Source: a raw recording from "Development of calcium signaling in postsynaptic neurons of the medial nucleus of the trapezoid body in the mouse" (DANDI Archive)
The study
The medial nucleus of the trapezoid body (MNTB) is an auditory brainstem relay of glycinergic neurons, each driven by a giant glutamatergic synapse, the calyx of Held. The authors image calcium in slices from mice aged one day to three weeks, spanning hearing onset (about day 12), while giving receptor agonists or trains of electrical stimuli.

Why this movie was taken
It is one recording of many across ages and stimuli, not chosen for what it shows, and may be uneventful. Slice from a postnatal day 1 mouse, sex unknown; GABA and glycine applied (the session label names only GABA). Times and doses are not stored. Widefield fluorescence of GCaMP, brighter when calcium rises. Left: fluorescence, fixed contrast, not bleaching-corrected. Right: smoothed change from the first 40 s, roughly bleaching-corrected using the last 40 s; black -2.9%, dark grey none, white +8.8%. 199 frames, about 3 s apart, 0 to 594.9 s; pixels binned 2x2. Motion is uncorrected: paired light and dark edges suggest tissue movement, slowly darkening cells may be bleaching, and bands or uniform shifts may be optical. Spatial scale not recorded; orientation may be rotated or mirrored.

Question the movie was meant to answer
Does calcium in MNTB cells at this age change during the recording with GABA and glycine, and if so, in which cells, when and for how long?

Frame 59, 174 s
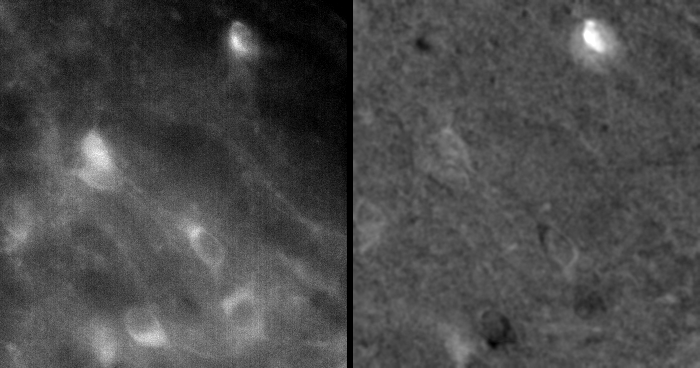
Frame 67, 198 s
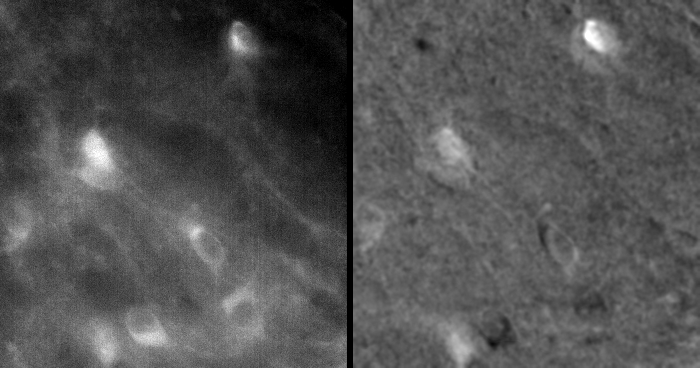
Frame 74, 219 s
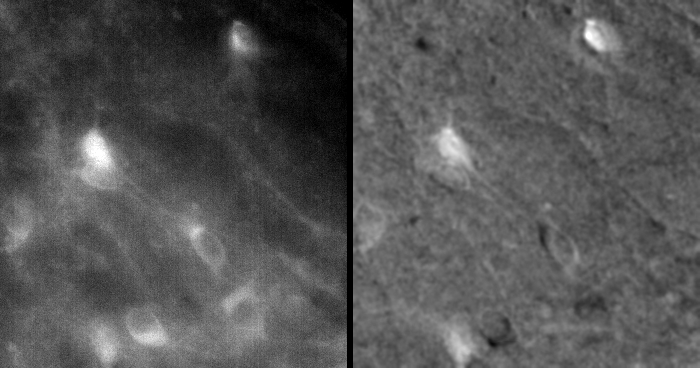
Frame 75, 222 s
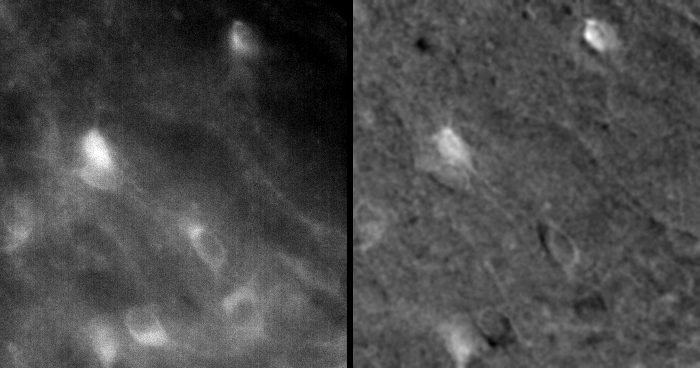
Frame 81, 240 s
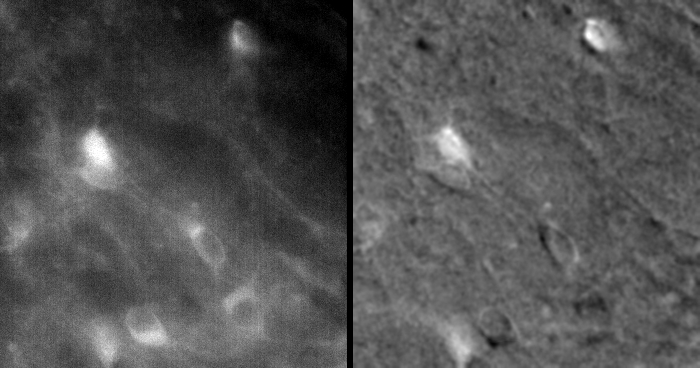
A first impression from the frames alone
Reversible box-shaped calcium fall suggests a silenced resting calcium entry. Frames show the soma dark at 150-222 s, slightly recovered at 240-270 s, and back with a light rim by 288 s, while the recording continues to bleach. Recovery rules out simple bleaching. The main return is faster than the plateau is long, and comes near the time the uppermost cell is back at its starting level. Inference: the cell had tonic calcium entry or ongoing firing at rest, removed while the agonist acted and released on washout or desensitization. That would make its first and last edges an internal marker of agonist exposure in a file with no stored application time.

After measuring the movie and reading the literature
Newborn hearing neuron reversibly dims during drug recording
In a brain slice from a one-day-old mouse given GABA and glycine, one bright auditory neuron of eight measured lost about a quarter of its calcium-indicator glow within about ten seconds as another cell lit up, stayed dim for about 140 seconds and then recovered, for a reason the recording cannot prove.

What is untested comes first. To say that GABA and glycine silenced a resting calcium entry one needs a perfusion log, a vehicle run, blockers, voltage and a pH control. None exists here. What follows is a well-measured fluorescence event with an inferred cause.

The drugs are expected to raise calcium: at postnatal day 1 chloride is high inside MNTB neurons and the source paper reports a transient rise. The uppermost cell does rise, from 133 s. Within one frame the lowest bright soma does the reverse. Against its surround it loses 26% of its fluorescence with a time constant near 3 s, stays low for 141 s with a slow upward creep, and returns from 275 s to 95-102% depending on the measure. The box is in the unregistered, unsmoothed left panel, so display correction did not make it. The low image is the earlier image scaled by about 0.74, with no change of size, no added blur, and light lost in wide apertures. Those tests go against defocus, movement and swelling; recovery goes against bleaching; the field step is half a percent. Slow drift and later blur near the return are the main blemish.

Of eight bodies, one shows the box. A second falls 15-20% in the same frame but does not recover. Four rise, three of them mainly later; one shows no clear step; one fades throughout. In another P1 animal one blurred soma falls about 20% at 132-141 s, also without recovery. My first test of that cell was biased, since placebo patches fell too; an independent template and a template-free contrast map support a cell-specific fall. The reversible box is seen in none of five other movies.

The likeliest account is that this cell had standing calcium entry which the agonists stopped. Depolarising channels can silence a cell by shunting or depolarisation block, and GABA also reaches GABA-B receptors. Against this, the two other falls do not reverse, and GABA can enhance firing in newborn cochlear nucleus. Acidification dimming GCaMP stays open, as does an unrelated change of state.

As a clock, the first edge is credible, since cells of both signs share it. The last edge is not: the top cell slides smoothly through it.

The passages of the paper I read describe no fall at this age; averaging 8-12 cells would hide one. Decreases are cited for second-week superior olive, and GABA silencing spontaneous calcium activity is known in adult hypothalamus. What remains new is one reversible fall at P1 beside a rising cell: a new case of a known kind, mechanism open.

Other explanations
1. Focus or movement (4%): against, size 1.01, no added blur at the fall, flux lost, sharpness without a step, patch shift of 0.2 px or less at onset. For, slow drift and some later blur around the return.
2. Bleaching (<1%): recovery.
3. Lamp, background, scatter, display or averaging (2%): field step about 0.5%; the box is present in unregistered, unsmoothed left-panel pixels.
4. Acid shift by bicarbonate leaving through GABA-A/glycine channels, dimming GCaMP (about 17%): untested. Against, seconds-fast return and no step in most neighbours. For, indicator pH-sensitivity (established knowledge), and cells may differ in pH handling.
5. Swelling (2%): size unchanged, and dilution alone would conserve flux.
6. Spontaneous change of state unrelated to drug (about 10%): against, onset within 1 s of the top cell, same frame as the right cell, and similar movie time in another animal. For, no vehicle movie, and the return has no partner in the top cell.
7. Other or undetermined (about 5%). Loss of excitatory network input, shunting, depolarisation block and GABA-B action are versions of the best explanation and cannot be separated.

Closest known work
Nearest opened: PMC13679670 (source) - same preparation, drugs and age, opposite sign; its Discussion cites a GABA/glycine calcium decrease in the second-week LSO (cited papers not opened). Left as new: a fall at P1, in MNTB, beside a rising cell, and reversible in one cell.
PMC13035435 (opened in passages): GABA suppresses spontaneous GCaMP transients in adult arcuate kisspeptin neurons, and muscimol first raises baseline in some; same idea of silencing ongoing activity, but adult hypothalamus and event rate, not a step in resting level.
PMC5990604 (opened in passages): some mouse cochlear nucleus neurons fire spontaneously from birth, largely intrinsically; supports tonic activity in newborn auditory brainstem, but is not MNTB and implies GABA can enhance firing, which cuts against simple silencing.
PMC4686958, PMC3428604, PMC3741556, PMC12292292: search openings only.

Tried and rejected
Other display gamma rejected. In-sample template regression for rec_16244095 rejected after placebo patches fell too, replaced by out-of-sample and template-free tests. Apparent repeat in rec_16244099 rejected for a focus jump. Upper-left patch's onset drop rejected as steady decline. Automatic search for falls in all six movies: the low cell is the largest in the main movie; most hits elsewhere are drift, focus or early fading. Searches for GABA/glycine calcium decreases and newborn MNTB spontaneous firing gave no direct match.

